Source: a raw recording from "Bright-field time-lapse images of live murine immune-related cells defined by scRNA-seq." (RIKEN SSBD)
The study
The depositors filmed single live mouse cells, then isolated each with an automated cell picker and assigned its type by single-cell RNA sequencing. One set covers three cell lines (T cell, leukemia, hematopoietic progenitor), imaged as a mixture (inferred from the file name); another covers primary blood CD4+ T, CD8+ T and B cells.

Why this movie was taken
It is one of many recordings in a collection pairing label-free movies with sequencing-defined cell types, and was not chosen for any event. It shows one cell assigned to the hematopoietic progenitor line. Nikon Ti2-E, 20x objective, greyscale bright field, one focal plane; brightness is optical contrast and depends on focus, not a reporter. 30 frames, 1 min apart, 0 to 29 min. The field is 32 x 32 µm, enlarged 4x (bicubic) to 0.08 µm per pixel, with fixed contrast and no frames dropped or averaged. The crop appears re-centred on the cell in each frame (inferred), so travel across the dish cannot be read. No treatment, stimulus or control is recorded; medium, temperature and substrate are unknown.

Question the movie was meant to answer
No specific question is stated; what can be seen of this cell's outline, size and internal contrast over 29 min, and does any of it change?

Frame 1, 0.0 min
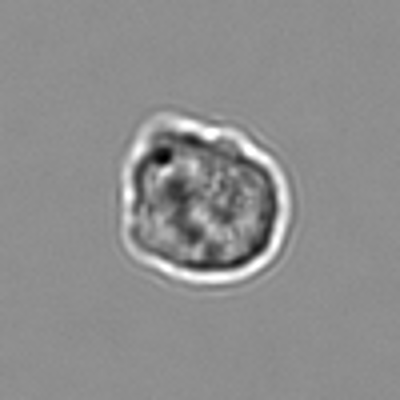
The system is a single mouse hematopoietic progenitor-line cell, a type that normally proliferates in suspension and does not need firm anchorage. In such cells generally, a large nucleus fills much of the volume, with a thin layer of cytoplasm holding mitochondria, vesicles and sometimes lipid droplets. An actomyosin cortex under the membrane pulls the cell toward a sphere, while local actin assembly or weakening of the cortex pushes out ruffles or blebs. With no stimulus recorded, the movie tests only how this cell's outline, size and interior behave unprompted over half an hour; sequencing, not appearance, supplies its identity.

At the start the cell is intact, about 12–13 µm across and rounded but not relaxed. Its margin is smooth along one broad arc, whereas the opposite side carries a low, uneven bulge with small indentations, so the cortex is probably being remodelled there. A single frame cannot separate a ruffle from a bleb. Just inside this bulge sits a compact dark body of roughly 1.5 µm, possibly a lipid droplet, granule or vacuole. The mottled interior probably combines chromatin and organelles, but no nuclear boundary is clear. The sharp, continuous edge suggests an intact membrane, without proving viability.

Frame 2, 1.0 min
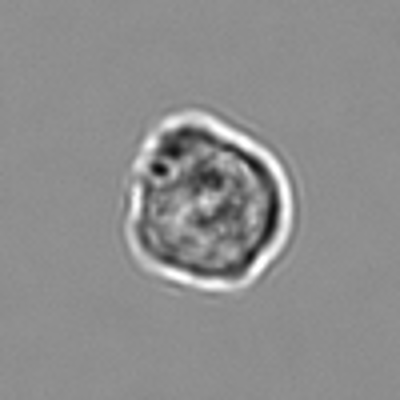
The progenitor cell is remodelling its surface within a single minute while keeping about the same overall size. The small indentations beside the bulge have smoothed out, and the bulge is now a broader, rounder lobe shifted along the margin. A blunt corner has also appeared on the formerly smooth opposite side. The cortex is probably changing its local tension and actin assembly at several places, but smooth lobes and corners at this interval still do not separate blebbing from ruffling.

A compact dark body still sits just under the membrane near the lobe, beside a shallow notch, with a second, fainter dark spot next to it. The sharper of the two is probably the earlier body, but both lie a little over 1 µm from its former place, one on each side, so which is which stays open. The spot could be another organelle coming into focus or a fold of the surface. The interior mottling is rearranged so fully that no in-plane turn restores the earlier pattern. Simple rotation therefore does not explain the change; rolling, organelle movement or a focus change could.

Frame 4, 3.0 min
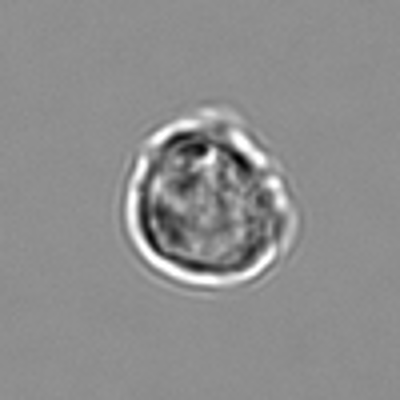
The progenitor cell keeps moving its surface activity around its margin, while its main body stays about 12–13 µm across. The flank that was notched has become a smooth arc and the blunt corner has rounded off, as expected if cortical tension recovers there. Meanwhile the lobe first spread into a broad, pale cap, then shrank to a thin, faint rim beyond the main edge. A second low, pale bulge now interrupts the side that was smooth.

These projections show little internal texture, so they are probably organelle-poor cytoplasm. Blebs, where membrane lifts from the cortex, or thin actin-driven ruffles would both fit, and one-minute sampling cannot decide between them. Rolling could also bring a different part of the surface into profile.

In the first minute the interior changes beyond recognition again, and a faint, ring-like dark body now sits near the lobe. It lies nearer the earlier faint spot (just under 2 µm) than the compact body (about 3.5 µm), so either could be its source. In the second minute the interior holds its place with almost no rotation, while that body stays near the lobe and becomes darker and elongated. Surface remodelling can thus proceed without the whole cell turning.

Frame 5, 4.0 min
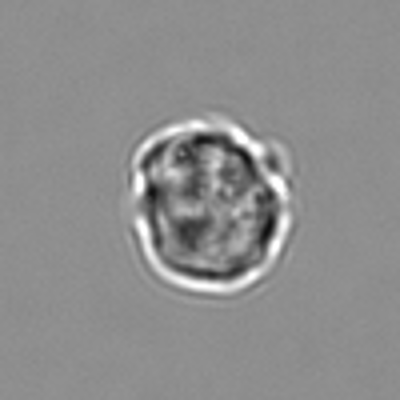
The progenitor cell has withdrawn one projection and raised another within a minute, so its surface activity is a turnover of short-lived protrusions rather than growth of one front. The pale bulge on the flank has gone, leaving a continuous edge, and the earlier lobe is down to a trace. Between those two sites, where the edge was notched a minute ago, a rounded knob about 2–3 µm wide now stands out. The main cell edge can still be followed beneath it. This fits a bleb, with membrane lifted off the cortex and cytoplasm filling it, but a ruffle folded above or below the focal plane could look similar. On the opposite side the edge has become weak and slightly indented.

The compact dark body is no longer distinct; a fainter, mottled patch lies near its former place. It probably moved out of focus, through organelle movement or rolling, so its loss need not mean it was broken down. The main body remains about 12–13 µm across.

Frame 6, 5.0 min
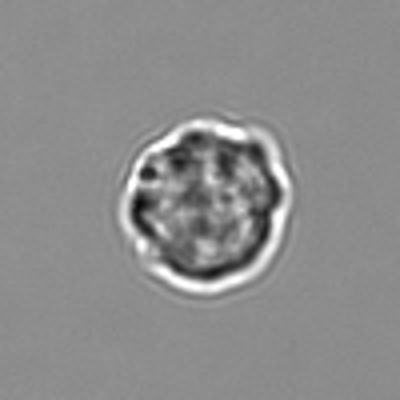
The progenitor cell has absorbed the knob into its main contour, while its opposite side has swung from slightly indented to a smooth, low bulge. The separating edge at the knob's base is gone, and cell contents now extend to a broad, angular shoulder. In blebs generally, the old cortex at the base can break down while a new one assembles under the lifted membrane, which would fit. However, retraction of the knob with neighbouring bulging, an actin ruffle settling back, or rolling could give the same outline. The weak, interrupted stretch of edge now lies further round the margin, next to the new bulge, so surface remodelling continues at several sites.

A compact, round dark body about 1.4 µm wide is again sharp just under the membrane, near the new bulge. Its size matches the earlier one, so that body may have returned to focus, but its path is not visible and it could be another organelle. The cell's overall size is little changed, so these changes look like local reshaping rather than swelling.

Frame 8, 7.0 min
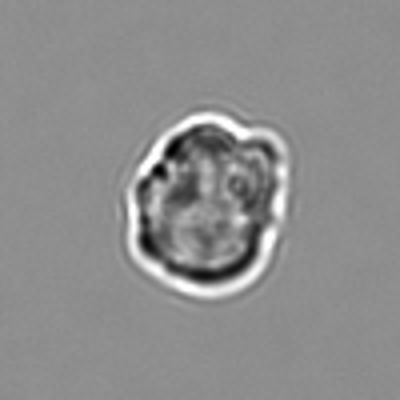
The progenitor cell has shifted from nearly round to slightly elongated and lobed, probably because cortical tension is now uneven around its margin. By 6 min a broad dome had risen beside the dark body, the weak edge on that flank had closed into a continuous contour, and a faint cap had appeared on the far flank. A minute later the cap is gone, and a cleft separates the dome from a rounded lobe on the earlier angular shoulder. The long axis has grown by roughly 1 µm while the width has barely narrowed, so the profile has spread by about 6% in the last minute. Redistribution within the plane cannot supply all of that. The cell may also have flattened or shifted in focus; its height is unseen, so swelling is neither shown nor excluded.

The new lobe contains curved bands, unlike the earlier pale projections. They could be a surface fold or ruffle, or optical fringes from its rounded surface. A ring about 1.5 µm wide nearby may be a vesicle or a defocused granule. The compact dark body persists through all three minutes beside a notch, supporting one lasting structure over this interval. The opposite half of the cell looks smoother, possibly as the nucleus comes into focus.

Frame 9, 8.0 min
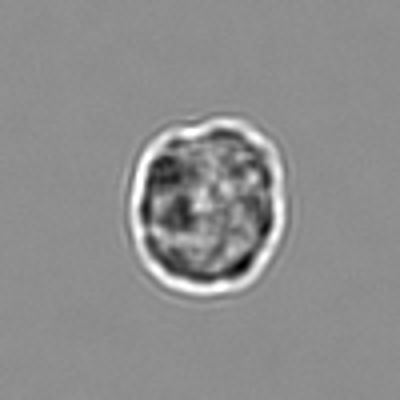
The progenitor cell has returned from a lobed shape to a more even oval within a minute, probably as cortical tension drew the dome and lobe back into the main body. The deep cleft has become one shallow dent beside a low swelling, and the edge is now continuous and nearly uniform. The outline has shortened by about 0.6 µm and narrowed only slightly, so the profile is about 6% smaller. Retraction fits this, but greater cell height or a focus shift could also reduce the profile, so volume loss cannot be inferred.

The dent lies roughly 4 µm from the former cleft, and an interior dark patch has shifted in the same sense and by a similar angle, about 40°, around the cell. The interior as a whole fits best with a smaller turn, about 20°. Unlike in the first minutes, partial in-plane rotation is plausible, although it would not flatten the lobe. The compact dark body and ring are no longer distinct, and the previously smooth half is mottled again, which weakens the idea of a stable view of the nucleus there.

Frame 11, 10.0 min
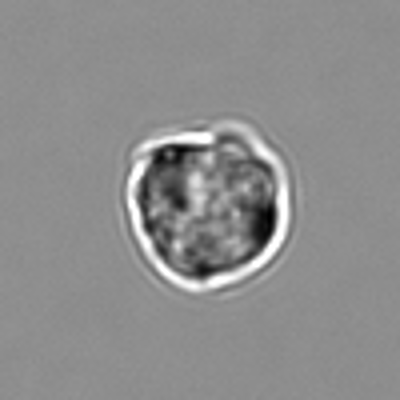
The progenitor cell first relaxed to its roundest shape in several minutes, then broke that symmetry again with a new protrusion. By 9 min the long axis had shortened and the width had grown, each by somewhat under 1 µm, so both measured about 12.5 µm. This suggests contents were redistributed as cortical tension evened out.

A minute later a pale dome about 3–4 µm wide rises near the last shallow dent, with a curved inner edge beneath it. This resembles the 4-min knob and fits a bleb filling beyond the old cortex, though a folded ruffle remains possible. Beside it the margin has flattened into a straight stretch, ending in a corner where two edges seem to overlap. The opposite pole is slightly pointed.

In the last minute an interior dark patch near one flank weakened and shifted slightly, while the dark area under the opposite flank's membrane appears further round in the same sense. A turn of up to about 20° in the plane could account for part of this, but the two shifts are unequal. Rolling, organelle movement or a focus change probably contributed too.

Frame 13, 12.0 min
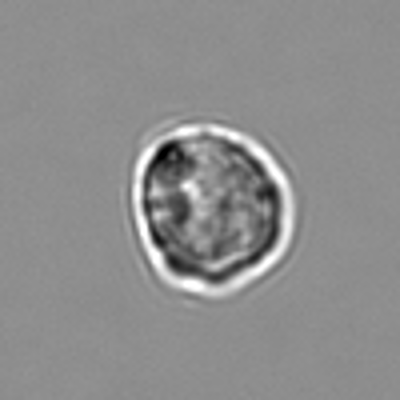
The progenitor cell widened its new dome, then merged it with the main body within two minutes. By 11 min the dome had become a broad lobe containing mottled material, so cell contents probably moved into it. The straight stretch beside it was still offset from the neighbouring edge, and the opposite pole bulged. A minute later the lobe and straight stretch form one even oval outline. Renewed cortical tension would explain this, whether the dome was a bleb or a ruffle.

The interior keeps its pattern well enough to suggest that the contents swung together by about 20° in the first minute and then turned little. Dark bodies lie along one flank, bordered by a bright streak, while the rest is finer-textured and rounded; this may be the nucleus beside clustered organelles. At the bulging pole, a dark crescent seen at 11 min now follows more of the margin, bounded inside by a bright line. It may be cytoplasm outside the nucleus or an older cortex, but an optical fringe is possible. The cell body lengthened by somewhat under 1 µm at 11 min and stays oval at 12 min, without sustained enlargement.

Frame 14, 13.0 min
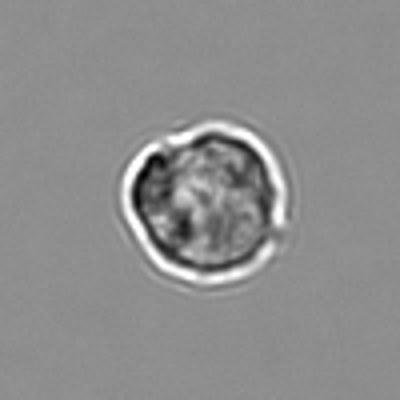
The progenitor cell has pulled its bulging pole back in and become rounder, while its margin has weakened at two new places. The long axis shortened by about 0.6 µm and the width hardly changed, so both are now 12–12.5 µm and the profile is about 5% smaller. Cortical tension rounding the cell would fit, with some contents probably shifted into its unseen height, though a focus change could also shrink the profile. The thick crescent at that pole has thinned to an ordinary edge and its inner bright line is gone, as expected if a shallow pocket of cytoplasm was retracted, again with focus as a possible contributor.

A shallow dent now lies beside the clustered dark bodies. On the opposite flank, the edge breaks for about 1 µm, with faint grey material just outside. This may be an early bleb or an out-of-focus ruffle; the textured interior and otherwise intact outline give no sign of lysis.

Dark patches on both flanks shifted in the same sense, roughly 15–20° around the cell, so modest in-plane rotation is plausible here. It would not explain the break or the lost crescent.

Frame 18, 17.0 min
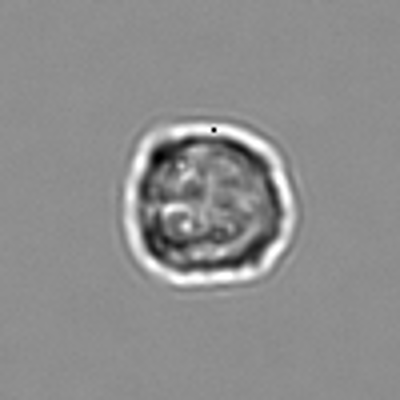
The progenitor cell rounded up, pushed out one pole and pulled it back within four minutes, probably as its cortex tightened, yielded locally and recovered. By 14 min the earlier break had closed without releasing visible contents, further evidence against lysis, and the profile was the smallest so far. At 15 min a dome stood at one pole and a blunt corner near the former break. By 16 min the corner had smoothed away and the dome had merged into a pear-shaped outline about 14 µm long, with a profile about 10% larger than at 14 min. A compact, tall cell thus probably flattened somewhat as its pole yielded, though focus could contribute. A minute later that pole is flattened, the cell is shorter along that axis and slightly wider and squarer, and the profile is unchanged, which fits redistributed contents better than growth.

A dark cluster stays near the same shoulder throughout, arguing against large in-plane rotation. The opposite margin is now scalloped, possibly by small folds or blebs. Curved bands and a ring of about 2 µm appear inside; these may be a vesicle or folded membrane, though a focus change could reveal them.

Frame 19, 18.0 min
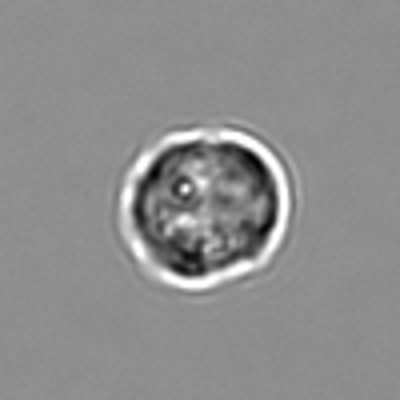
The progenitor cell has evened out its squarish outline and drawn its profile in by about 6%, while its cortex yields at new sites. The sharp shoulder and flattened pole are now rounder and the outline is about 13 by 12 µm. Tension spreading more evenly and raising the cell's unseen height would explain this, although a focus shift could also trim the profile. The scalloped margin has become one broad, shallow dent beside a rounded bulge, consistent with small folds or blebs being absorbed. A narrow notch interrupts another stretch of edge, and a faint, low rim along one flank could be an early bleb or an out-of-focus ruffle.

Inside, the curved bands have faded and a bright spot with a dark ring, about 2 µm across, stands out. It is probably a refractile vesicle or lipid droplet, but either of two earlier bright spots could be its source. The shoulder cluster is weaker, while dark material now sits beneath the bulge. Dark marginal patches shifted in the same sense but unequally, so slight rotation is possible, with rolling, organelle movement or a focus change contributing.

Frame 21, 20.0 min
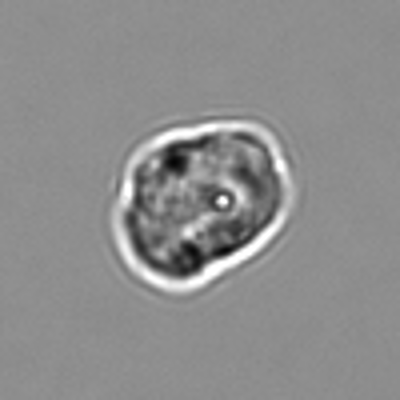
The progenitor cell has gone from nearly round to elongated and lobed in two minutes, probably because its cortex tightened along the flanks and yielded at the poles. By 19 min the narrow notch and broad dent had smoothed out, while a dome rose beside a corner and dent. A minute later the long axis is nearly 15 µm, up by roughly 1.5 µm, while the width has narrowed by only about 0.4 µm. The profile has therefore spread by about 7% in that minute, so redistribution within the plane is not enough. Some flattening of the cell, or a focus change, probably adds to it; real growth this fast is unlikely. Shallow dents on opposite flanks make a slight waist, but this alone is not evidence of division. One pole contains smooth grey material outside a curved dark band, possibly organelle-poor cytoplasm.

The refractile body, probably the same vesicle or droplet, shifts nearly 4 µm in the first minute and about 2 µm in the next. In the second minute the dark cluster near the opposite pole barely moves, arguging against simple in-plane rotation; internal flow, transport or rolling remain possible.

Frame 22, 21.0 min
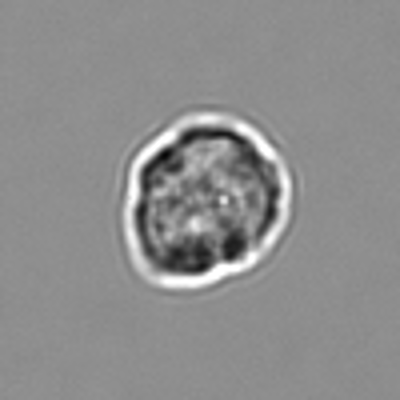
The progenitor cell has drawn its elongated poles back in and become rounder within a minute, probably as cortical tension evened out along its length. The long axis has shortened by roughly 1 µm to about 14 µm, and the width has grown by slightly under 1 µm, which again fits redistributed contents better than a volume change. The waist has not deepened all round. One dent has sharpened into a narrow notch, but a low dome now rises beside the other, so this looks like local cortical remodelling, with no sign of a dividing furrow.

The smooth grey pole has narrowed to a thin pocket near the edge, as expected if a shallow protrusion was being reabsorbed. A dark body about 1.5–2 µm wide sits beside the notch, but its origin is unclear. The refractile body stays almost in place while losing its dark ring and brightness, so it probably left best focus rather than being broken down. The opposite dark cluster also fades with little displacement, arguing against large in-plane rotation.

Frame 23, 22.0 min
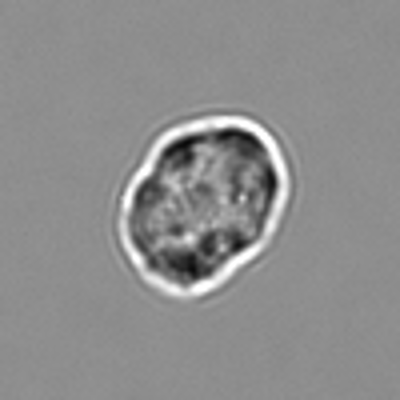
The progenitor cell has elongated again within a minute, probably because its flanks tightened while its poles yielded, so the recovery at 21 min was brief. The long axis is up by about 0.5 µm to roughly 15 µm and the width is down by about 1 µm, which fits redistributed contents better than growth. The narrow notch has opened into a shallow, nearly straight flank, and the dome and thin pocket on the neighbouring side have joined a smooth arc. A new dent on the opposite flank sets off a broad lobe, and one pole is slightly pointed. These dents keep changing place and depth, which argues further against a division furrow.

Two bright spots, probably the same ones as before, moved apart along the new long axis from about 3 to 5 µm. That exceeds the cell's lengthening, so internal flow, transport or rolling probably contributed. The dark body by the former notch has given way to dark patches around a small bright spot, perhaps a vesicle cluster or a focus change.

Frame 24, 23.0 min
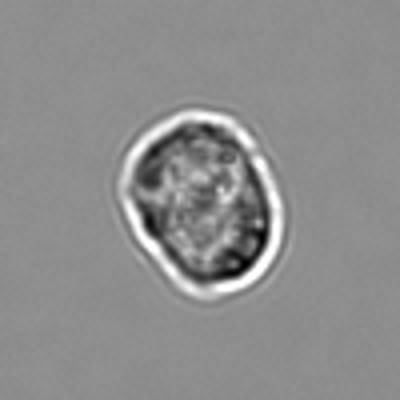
The progenitor cell keeps its elongated shape, at roughly 14.5 by 11.5 µm, but its long axis has swung by about 50–60° in one minute. In-plane turning of the whole cell probably accounts for most of this, because length, width and profile area barely changed and the old outline fits the new one closely once turned by that much. The dark cluster at one pole and the dark patch on the opposite side both moved around the margin in the same sense, by roughly 45–55°. The cell therefore seems weakly anchored, if at all. The bright interior spot, if it is the same one, shifted inward by nearly 2 µm instead of following them, so internal flow or rolling probably contributed as well.

The cortex also kept remodelling: the deep dent beside the broad lobe has opened into a shallow, straighter flank ending in a blunt corner, while the margin beyond the cluster is now smoothly convex. Rigid turning would preserve those features. A narrow break with slightly offset ends now interrupts another stretch of edge, perhaps a local fold or early bleb; no contents visibly escape. Near it, a ring just over 1 µm wide may be a vesicle or a defocused granule.

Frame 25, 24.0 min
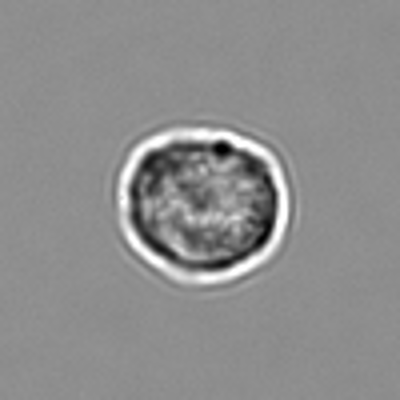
The progenitor cell has pulled in its long axis and rounded up within a minute, probably because cortical tension recovered at its poles. Its length falls by more than 1 µm to about 13 µm while its width grows by only about 0.3 µm, so the profile shrinks by about 6%. As at 8 min, the widening does not make up for the lost length; the cell may have become taller, or focus may have shifted, so volume loss cannot be inferred. The remaining long axis points about 60° away from its last direction, so further turning is possible, but rotation alone would not shorten it. The blunt corner has softened and the narrow break has closed, which supports a temporary fold or bleb over a lasting rupture.

A very dark, compact body about 1.4 µm wide now sits beneath a slight dent in the margin. It matches the size of the body seen in the first minutes, but it also lies close to the former ring and could be that granule or vesicle at another focus. The dark polar cluster and its bright spots have given way to finer mottling and a thin dark rim, through dispersal, rolling or defocus.

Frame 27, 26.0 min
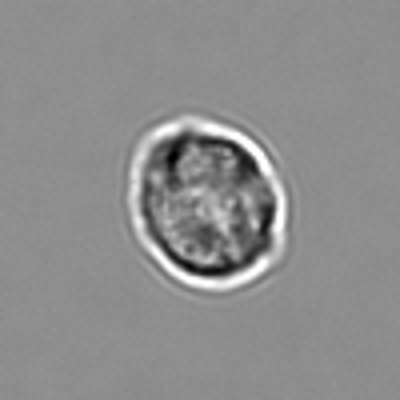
The progenitor cell has rounded up and then elongated along a new axis, probably because cortical tension first evened out and then fell at different poles. It passes through a nearly circular outline about 13 µm across at 25 min, then becomes an oval of roughly 14 by 12 µm a minute later, which fits redistributed contents better than growth. A dark patch near one shoulder barely moves as the new axis forms, so reshaping explains it better than whole-cell turning.

At 25 min, the edge has a narrow gap with faint material outside, and a second pale bump stands on a nearby flank. Both are gone by 26 min, leaving a blunt peak near the gap, while a new dent with an offset edge appears elsewhere. Brief blebs or ruffles would fit, with no visible sign of lysis.

The compact dark body stays in place for one minute beside the gap, then is no longer distinct; movement out of focus remains likelier than breakdown.

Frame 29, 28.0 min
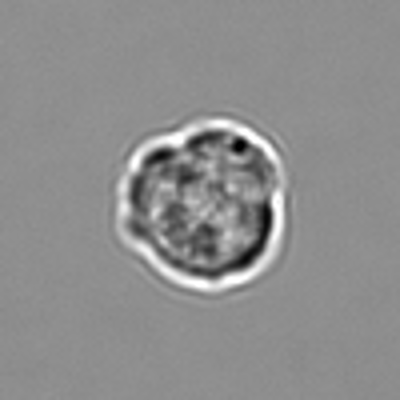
The progenitor cell has broken its even oval into several lobes, probably because its cortex yielded at several places while the margin between them stayed under tension. By 27 min the dent left at 26 min has opened into a nearly straight flank, the opposite flank has straightened too, and a pale corner with an offset edge juts out beside the shoulder. A minute later the straight flanks bulge and the corner has given way to rounded lobes separated by shallow clefts. One low lobe holds a pocket of grey material outside a curved inner line, as in a bleb filling beyond the old cortex, though a folded ruffle remains possible. The outline is still about 13 µm across, but its profile has grown by about 8% over the two minutes. That stays within the earlier range, so some flattening as the lobes spread, or a focus change, is likelier than true growth.

A shoulder patch shifts by only about 1 µm in the last minute, arguing against large whole-cell rotation. A sharp dark body about 1.2 µm wide reappears under the membrane, which supports movement in and out of focus over breakdown if it is the earlier body.

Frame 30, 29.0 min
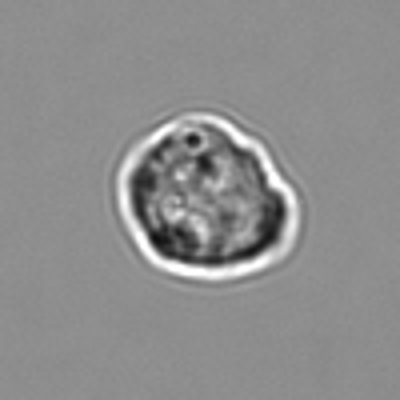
The progenitor cell has smoothed its lobed side and dented the opposite flank within a minute, probably because cortical tension recovered on one side and became uneven on the other. The clefts and grey pocket have given way to a continuous, gently curved edge, as expected if a bleb or ruffle was reabsorbed. The other flank, previously convex, is now flattened by two shallow dents beside a rounded bulge. The outline is about 14.5 by 13 µm, within its earlier range.

A dark body of the same size, now ringed by a bright halo, lies almost 4 µm from its last position. The dark crescent beneath the bulge barely moved, so internal flow, transport or partial rolling explains this better than in-plane turning; a second granule remains possible.

The movie ends with the cell still reshaping, without sustained enlargement, division, lysis or a lasting front. Whether its protrusions are blebs or ruffles stays unresolved.

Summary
A progenitor-line cell's shape reflects a contest between its actomyosin cortex, which generally rounds the cell, and local cortical weakening or actin assembly, which pushes the surface out. Forces were not measured here, so the tension changes are inferred. At 0 min the cell was about 13.5 by 12 µm, with one uneven bulge. Short-lived protrusions then rose and merged back, usually within one or two minutes: a knob at 4 min, a lobe and cleft at 7 min, domes at 10–12 and 15–16 min, and several lobes at 28 min. Blebs in other cells expand in 10–30 s and retract over 1–2 min (PMC4632591), so this pace fits blebs but does not exclude ruffles. The whole cell also alternated between rounder outlines (9–10, 13–14 and 25 min) and elongated ones (7, 20, 22–23 and 26 min), reaching nearly 15 µm. Length and width tended to change in opposite senses, as expected if contents were redistributed; blebbing cells generally keep their volume (PMC9337749). The match was incomplete: the profile spread or shrank by 5–7% in some single minutes, which points to changing height or focus. Inside, mottling and compact bodies rearranged through flow, transport, turning, rolling or focus change. At 29 min the edge was intact and still reshaping, with no visible division or lysis.

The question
The movie answers this partly. The outline clearly changes: a bulge on one side at 0 min, a lobe and cleft at 7 min, a squarish form at 17 min, an elongated form at 22 min and a dented flank at 29 min. The projected area fluctuates between about 115 µm² (14 min) and 132 µm² (7 min), equivalent to discs 12–13 µm across, and shows no trend; cell height is unseen, so volume is unknown. Internal contrast also changes, including bands and rings at 7 and 17 min and a compact dark body at 0 and 29 min, but one focal plane cannot separate organelle movement from rolling or defocus. Re-centring hides migration. One cell without a control cannot show that this behaviour is typical of the line: in two other recordings of it, one cell made similar brief corners, while another carried a knob- or finger-like protrusion for much of the time.

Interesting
1. Protrusions keep changing site without establishing a lasting front. The cortex may be unstable while the cell lacks stable polarity or adhesion. The turnover is certain; its cause is not. Imaging membrane and F-actin every 1–2 s, with myosin II or Arp2/3 inhibition, would separate blebs from ruffles; adhesive and non-adhesive substrates would test anchorage.

2. The cell repeatedly elongates and rounds along changing axes (19–26 min). Shifting cortical tension could drive this, but the largest single swing of the axis, 50–60° between 22 and 23 min, looks mostly like the whole cell turning with its shape kept. I am fairly sure of the shape changes, less sure of how much is turning, and see no established period. Fast three-dimensional imaging with labelled myosin II would separate the two and measure volume.

3. A compact dark body, about 1.2–1.5 µm wide, recurs near the membrane (0–1, 5–7, 24–25 and 28–29 min, with fainter or distorted candidates at 2–3 min), often beside a dent or protrusion. It may be one lipid droplet, granule or vesicle carried by internal flow. Identity and continuity are uncertain, and the association may be chance. Neutral-lipid and lysosome dyes with three-dimensional tracking would test this.

